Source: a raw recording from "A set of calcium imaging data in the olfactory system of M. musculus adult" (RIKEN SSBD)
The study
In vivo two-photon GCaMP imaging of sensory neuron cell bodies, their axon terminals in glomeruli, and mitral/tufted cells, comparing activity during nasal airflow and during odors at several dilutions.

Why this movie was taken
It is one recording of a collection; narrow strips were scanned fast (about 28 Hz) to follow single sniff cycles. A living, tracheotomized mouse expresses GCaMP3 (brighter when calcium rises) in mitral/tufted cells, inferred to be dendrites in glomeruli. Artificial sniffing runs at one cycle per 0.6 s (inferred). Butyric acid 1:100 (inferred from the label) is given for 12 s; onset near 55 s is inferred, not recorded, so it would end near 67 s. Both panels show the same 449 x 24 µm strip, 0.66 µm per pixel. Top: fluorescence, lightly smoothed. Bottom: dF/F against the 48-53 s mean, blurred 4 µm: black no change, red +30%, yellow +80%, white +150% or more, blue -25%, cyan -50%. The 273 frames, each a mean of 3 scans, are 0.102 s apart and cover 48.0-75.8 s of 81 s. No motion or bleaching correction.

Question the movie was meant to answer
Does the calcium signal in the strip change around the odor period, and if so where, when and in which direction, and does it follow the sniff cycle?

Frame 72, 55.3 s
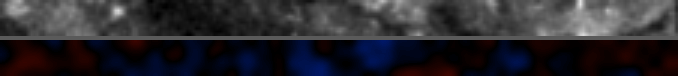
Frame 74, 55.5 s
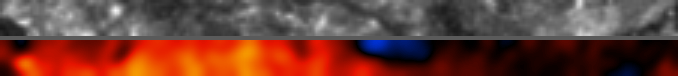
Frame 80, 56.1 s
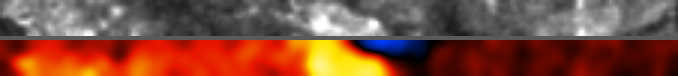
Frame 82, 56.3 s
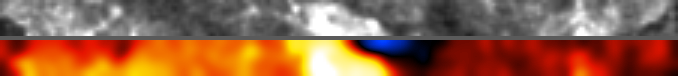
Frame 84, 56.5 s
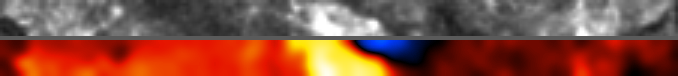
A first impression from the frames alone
Patch suppression is nearly complete before the core reaches full excitation and does not grow with it. Seen: at 55.5 s the patch is already at about -12% while the core is only modestly raised. When the core rises to about +150% by 56.2-56.3 s, the patch only reaches about -15 to -17%. It misses its air peaks and does not dip with each core peak. Later its residual cycling rises with or just after the core. Inference: this mismatch in timing and size argues against graded inhibition driven mainly by the adjacent core. Better fits are direct odor suppression of its sensory neurons, inhibition recruited by the earlier broad response, or a floor where ongoing drive is simply removed. The floor is a serious alternative, because a silent patch could fall no further. Light spilling over from the core could also hide deepening.

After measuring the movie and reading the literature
Odor quickly flattens a patch's air-driven pulses
In one mouse smelling butyric acid, a patch of the smell center that normally pulses with each puff of air misses its next pulses and sinks to a flat level in about one sniff, in all four repeat recordings; what switches it off was not tested.

The driver of this suppression could not be tested: no trial here silences the core, changes the dose or images the sensory axons. What is seen comes from four repeat trials in one mouse.

Before odor, the bright patch pulses with every 0.6 s artificial sniff; all 12 measured sniffs in each trial do so. With butyric acid it misses its peaks in 4 of 4 trials and settles on a flat level.

The first reader's values are right: -13% at 55.45 s with the core at +30%, then -15% at 56.26 s with the core at +137%. The reading of the first value is not. It is about as low as a normal trough (0.348, mean trough 0.389, lowest 0.354) and only about 70% of final depth. The flat level arrives about 55.9 s, after the core's first peak and before its larger second one. The patch changes detectably one frame after the core in 4 of 4 trials, though an earlier start could be hidden between peaks.

From sniff 1 to 2 the core roughly doubles (1.9-2.4x) while patch depth grows 1.3-1.6x. I modelled air-driven activity smoothed by indicator decay. Inhibition proportional to the core fails in 4 of 4 trials, for five patch outlines, and with fitted light spill. A switch to a floor fits within the pre-odor residual. Core-driven inhibition with a floor does about as well in three trials and worse in one. So simple proportionality is excluded; the core is not. The broad left-end response and direct receptor suppression remain equally open.

Measurements against a floor: subtracting the right-hand field makes the patch dip with the core in 4 of 4 trials (r -0.26 to -0.67), though that field may itself respond. No single driver predicts the later partial escape well. Depth then follows the fading dim stretch better than the core, but slow drifts make this weak and trial 2 moves at that time.

Could processing have made it? Each frame averages three scans and the color panel is blurred 4 µm, so times are good to about 0.1 s, and blur mixes core light into the patch edge; model fits used the less smoothed gray panel. At its peak 11-30% of core gray pixels are saturated, which understates core growth and makes rejection of linear inhibition conservative. Patch pixels are not clipped at zero. No onset frame moves more than 1 px. Fluorescence zero is unknown, so complete silence is inferred.

The nearest opened paper, PMC8059884, finds that mitral/tufted suppression usually accompanies reduced glutamate. PMC11908152 finds suppression scaling with excitation across doses. The probable source paper was not available. This is a repeatable but ordinary case.

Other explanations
(a) Graded inhibition linearly proportional to core, no floor: rejected in 4 of 4 trials (rmse 0.044, 0.034, 0.041, 0.024, 1.6-2.8x the step model). Adding fitted core spill does not rescue it (0.0438, 0.0337, 0.0403, 0.0236). About 5%.

(b) Core-driven inhibition WITH a floor: not excluded. Rmse 0.0165, 0.0136, 0.0214, 0.0148: essentially equal to the step in t5 and t2, slightly worse in t4, clearly worse in t1. With fitted spill of 0.04, 0.06, 0.00, 0.06 it reaches 0.0158, 0.0118, 0.0214, 0.0128. The core is already strongly active in sniff 1, so the first reader's size argument does not exclude the core. About 25% as driver.

(c) Inhibition from the broad early response, rectified: the left end fits 4 of 4 about as well as the step (0.0156, 0.0135, 0.0148, 0.0150); the dim stretch fits worse in t4 and t1 (0.0233, 0.0288). After sniff 4, raw depth correlates with dim-stretch decay (r -0.93, -0.80, -0.58, -0.31) more than with core (-0.52, -0.56, -0.23, +0.15). These are slow drifts, t2 has motion then, so weak. About 30%.

(d) Receptor-level suppression of the patch's sensory neurons: fits as a step; not directly tested. About 40%. Drivers (b)-(d) are not mutually exclusive and the ranking is inference.

(e) Background brightening masks deepening: about 25-30%, not excluded (right-field subtraction).

(f) Motion, bleaching or clipping as cause at onset: under 5%; 0 frames over 1 px in 54.6-58 s in 4 of 4 trials.

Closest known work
Nearest: PMC8059884 (passages opened). Simultaneous glutamate and calcium imaging in mitral/tufted glomeruli; suppressive calcium responses nearly always came with reduced glutamate, and the authors name adaptation, receptor-level inhibition or loss of external tufted drive. Same: suppression read as removal of ongoing drive. Left as new: only the sniff-by-sniff description of one air-driven patch reaching a flat level before its neighbor's larger peak.

PMC11908152 (passages opened): suppression scales with excitation across concentrations, fitted by a sigmoid. Differs: awake, field averages, across doses. It speaks for graded inhibition, and a sigmoid also allows saturation.

PMC6367436 (passages opened): strong lateral inhibition is scarce (about 5% of spots). Differs: optogenetics and unit recording.

PMC7335155 (passages opened): inhibitory responses and antagonism in sensory neurons. Differs: presynaptic.

PMC13116878 (passages opened): airflow drives glomerulus-specific basal activity. Differs: basal maps.

PMC3610170 (passages opened): no matching result in the passages read.

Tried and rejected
Raw dF/F as the depth measure: rejected, it mixes in the normal trough; sniff template and per-sniff means used instead. Linear core inhibition, with and without spill: rejected in 4 of 4. Dim stretch as sole driver: not adopted. Trial 2 escape after 58 s: dropped for motion. Changing decay constant (0.15, 0.26, 0.40 s) left linear core worst in every trial. Five patch ROIs gave the same floor-over-linear ranking. Background-corrected depth: not claimed, corrections disagree.

